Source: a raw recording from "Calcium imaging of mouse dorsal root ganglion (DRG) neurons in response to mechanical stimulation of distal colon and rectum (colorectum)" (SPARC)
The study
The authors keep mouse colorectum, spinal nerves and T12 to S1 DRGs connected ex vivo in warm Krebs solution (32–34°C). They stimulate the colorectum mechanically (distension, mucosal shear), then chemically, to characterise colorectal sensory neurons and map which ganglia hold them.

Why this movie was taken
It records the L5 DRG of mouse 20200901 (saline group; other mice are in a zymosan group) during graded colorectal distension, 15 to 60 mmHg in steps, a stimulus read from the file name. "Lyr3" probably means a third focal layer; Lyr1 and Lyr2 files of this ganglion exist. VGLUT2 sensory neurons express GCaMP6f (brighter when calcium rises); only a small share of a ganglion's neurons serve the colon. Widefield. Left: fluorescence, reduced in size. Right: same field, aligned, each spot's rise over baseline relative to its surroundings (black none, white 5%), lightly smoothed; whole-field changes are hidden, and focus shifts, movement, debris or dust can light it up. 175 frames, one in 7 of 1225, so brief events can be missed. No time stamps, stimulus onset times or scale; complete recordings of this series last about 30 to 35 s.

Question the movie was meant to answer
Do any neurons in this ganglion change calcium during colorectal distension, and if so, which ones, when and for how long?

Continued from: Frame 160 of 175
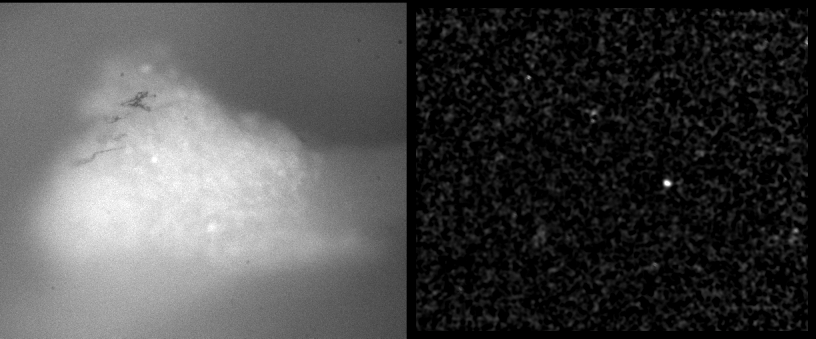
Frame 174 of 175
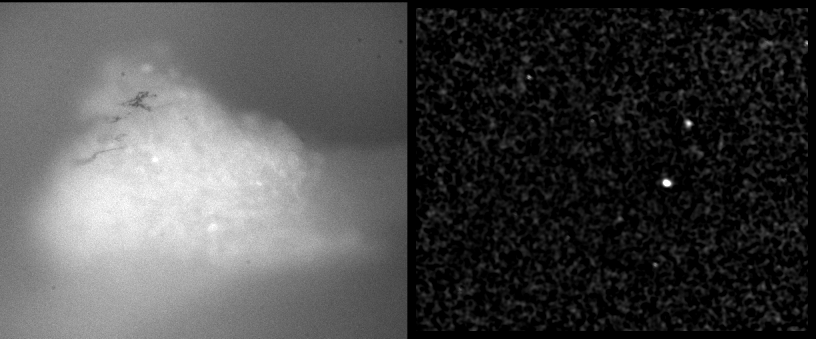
The second strongly active VGLUT2 neuron is still gaining calcium, while another neuron at the ganglion's rounded margin begins to load. The first sits at the map's ceiling, but its raw fluorescence keeps climbing with small dips, from about 6% to 9% above baseline, levelling near frame 171. Its firing therefore continues for at least 3 s, if the usual recording length applies; a slow indicator decay cannot produce a further rise.

The newcomer emerges from the flicker at about frame 161 and climbs, faster from frame 168, to a compact signal near 5%. Marks beside dust stay weak, which favours calcium over movement, though it lies at a tissue edge. The earlier margin neuron returns weakly, then fades almost away, so its long activity is ending.

Both rises come 5 s or more after the ganglion's last pull relaxed. In a companion recording of this ganglion at nearly the same focus, the same spot at the rounded margin is active much earlier relative to the pulls, and the strong neuron is silent. Firing that does not repeat with the stimulus is probably spontaneous.

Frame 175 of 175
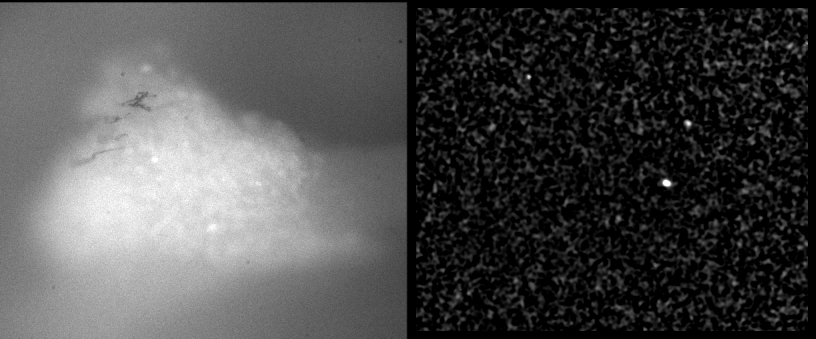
The ganglion ends the recording with two VGLUT2 neurons still loaded with calcium, and nothing clearly changes in this last step of roughly 0.2 s, if the usual recording length applies. The strongly active neuron, some 8–9% above baseline, and its neighbour at the rounded margin, near 5%, both hold their rises, so neither decay is captured.

Taken together, roughly ten neurons change calcium, one after another. The lower neuron gives one complete transient of about 3 s at half height, and the strong neuron among the shallower somata a late rise that outlasts the movie; the others are weaker, lasting from about 3 s to more than 14 s. None follows the four pulls on the ganglion that probably mark the pressure steps, and the strongest bursts come after the last of them. Sparse spontaneous firing therefore fits better than colonic stretch responses. The pressure record itself, and repeats in this same focal plane, would confirm it.

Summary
The L5 ganglion houses sensory neuron somata. Stretch of the colorectal wall should open mechanosensitive channels in colonic endings, and spikes reaching the soma then admit calcium, which brightens GCaMP6f until pumps clear it. Times assume the usual 30–35 s recording.

The tissue itself probably shows when the gut was distended. The ganglion is displaced four times, at about frames 9–32, 40–64, 73–97 and 105–130, further from the third to the fourth. The same pattern appears in both companion layers of this ganglion and, within a frame or two, in an L6 ganglion of another mouse, where neurons fire with the displacements; a mucosal-shear recording lacks it. Steps of 5 s, as published for this kind of preparation (PMC6513768), would match the roughly 25 frames of each.

Most VGLUT2 neurons stay quiet. About ten change calcium, in turn. One near the upper margin is weakly raised from the start to about frame 25; its neighbour (frames 17–64) and a cell in the upper ganglion (27–60) follow. A margin neuron holds a few percent from about frame 88, waning after 150. A central neuron beneath the dark strand peaks near 118, one toward the tapering end near 128, and one just inside the margin neuron near 144. The lower neuron jumps to about 6% at frames 135–137 and is nearly cleared by 160. A neuron deeper among the somata starts at 155–156 and reaches about 9%; another at the rounded margin starts near 161 and reaches about 5%. Both outlast the movie.

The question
Yes, some neurons change calcium, but no convincing response to distension is seen. None repeats with the four displacements. The two strongest bursts, and the newcomer, start after the last displacement relaxes, the lower one about a second later and the others 5 s or more. The margin neuron starts late in the third and runs through the pause, the fourth and beyond. The early cells are active before or between steps and do not jump at them. The central neuron, which starts near the onset of the fourth, is the only one with suggestive timing, but it rises slowly, sags while the tissue is still displaced, and its place is silent at that step in the companion layer of nearly the same focus.

Spontaneous firing is therefore the better reading. This fits earlier work in which only 7 of 791 colorectal afferents lay in L5, all high-threshold (PMC6513768). Caveats: the displacements stand in for the missing pressure record, one frame in seven is kept, and colonic afferents outside this focal plane would be missed.

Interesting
1. The ganglion's movement works as a stimulus clock. It comes from the pull of the distended gut, probably through the connected nerves, and it marks each step in recordings that carry no time stamps. I am confident of the pattern, fairly confident of the cause. Comparing it with the pressure log would settle it; it could also date responses in the other distension recordings.

2. The firing does not repeat with the stimulus. In the companion layer of nearly the same focus, the rounded-margin spot is active at about frames 130–155 instead of at the end, and the lower and strong neurons are silent. Confidence that these cells are not locked to stretch is moderate to high, lower for the central neuron. Several repeats in this plane, and recordings without distension, would test it.

3. Signals of 2–3% last about 3 to more than 14 s, next to bursts of 6–9%. They could be low-rate firing from the soma, from axons cut in the dissection, or from targets other than the colon. In healthy anaesthetised mice about 10% of L4 neurons were classed as spontaneously active by calcium imaging (PMC11017743), so some such firing is plausible, though this ex vivo setting differs. Confidence is good for calcium, low for origin. Lidocaine or tetrodotoxin on the spinal nerve would separate somatic from peripheral drive.

